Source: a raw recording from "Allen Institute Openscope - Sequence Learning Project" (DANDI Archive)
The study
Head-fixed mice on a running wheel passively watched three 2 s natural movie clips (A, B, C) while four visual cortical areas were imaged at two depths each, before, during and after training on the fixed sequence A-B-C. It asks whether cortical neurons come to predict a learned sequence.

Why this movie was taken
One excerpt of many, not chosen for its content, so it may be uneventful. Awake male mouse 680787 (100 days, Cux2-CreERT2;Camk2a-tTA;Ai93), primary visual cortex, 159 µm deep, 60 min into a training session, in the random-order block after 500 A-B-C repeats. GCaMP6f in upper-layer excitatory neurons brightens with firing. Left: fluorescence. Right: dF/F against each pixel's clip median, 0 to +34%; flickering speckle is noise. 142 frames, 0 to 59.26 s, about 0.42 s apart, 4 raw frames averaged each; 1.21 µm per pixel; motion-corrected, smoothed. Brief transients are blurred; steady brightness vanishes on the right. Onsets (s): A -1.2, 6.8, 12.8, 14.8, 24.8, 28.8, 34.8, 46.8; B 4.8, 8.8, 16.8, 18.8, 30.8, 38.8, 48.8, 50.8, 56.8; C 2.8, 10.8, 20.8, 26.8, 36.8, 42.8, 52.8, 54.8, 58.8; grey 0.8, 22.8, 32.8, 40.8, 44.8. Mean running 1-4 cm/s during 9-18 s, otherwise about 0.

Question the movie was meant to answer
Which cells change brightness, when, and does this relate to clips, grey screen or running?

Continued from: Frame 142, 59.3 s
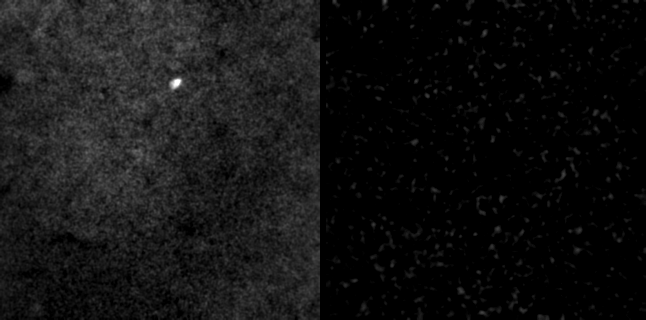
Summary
In these layer 2/3 excitatory neurons, spikes let calcium in, GCaMP6f binds it and the soma brightens; clearance then darkens it. Most cells stay silent while small, changing groups fire briefly. A lower-left pair is raised late in every clip A (0.0, 8.0, 14.3, 16.0-16.4, 26.1, 30.3, 36.2 and 47.9 s). The brightest neuron fires hard from the grey screen through C (1.3 to about 5 s), then stays mostly near its median. An upper-left cell fires late in B at 6.7, 10.5-10.9 and 52.5 s. Running (9-18 s) accompanies fast turnover: a lower-right pair at 10.1 s, a left-edge soma at 10.9-11.3 and 13.9 s, and a right-of-centre cell until 15.6 s. Sparser firing continues at rest. A right-edge neuron has long bouts around 25-28 and 32-46 s. Scattered cells fire together at 47.1 and 50.4 s; nearly all are quiet by 59.3 s.

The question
Largely answered for one pair, partly for the rest. The lower-left pair follows clip A: both cells rise 1.1 to 1.8 s into all eight showings, by 7 to 48%, and almost nowhere else. It does so at rest and during running, and after A, B, C or grey, so it follows the clip rather than its place in the order. An upper-right cell often joins at 1.5 to 1.6 s. The upper-left cell is clear 1.7 to 1.9 s into three of nine Bs. A left-of-centre cell fired in three of five greys. These weaker links rest on few repeats among many cells. Grey did not consistently drive the brightest or right-edge neurons. The left-edge neuron was strong only during running, but there was only one bout. Anticipation cannot be tested well here.

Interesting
First, the lower-left pair keeps its timing while the size and balance of its responses vary, and its left cell tends to lead. This fits shared A-driven input with variable gain; other work also finds movie responses stable in timing but not in strength (PMC8397750). Confidence is high for the link to A, low for the wiring; noise correlations across the full session and stimulating one cell optically would test it.

Second, the upper-left cell may be truly tuned to late B. In a recording of the same mouse and field ten days later, the cell at the matching place rises at the end of all nine Bs, while the lower-left pair shows no A response. Confidence is moderate; following both cells through all sessions would show whether training or drift changed them.

Third, the haze carries a clip signal. In all eight As it falls by about 2 to 5% between roughly 1.2 and 1.7 s, so the alternation seen during running was largely the course of A. It changes less in dark vessels than in tissue, which argues against screen light. Visually driven neuropil fits, and in other work neuropil answers more reliably than nearby somata (PMC5519560). Confidence is moderate; a calcium-insensitive marker would exclude axial movement.

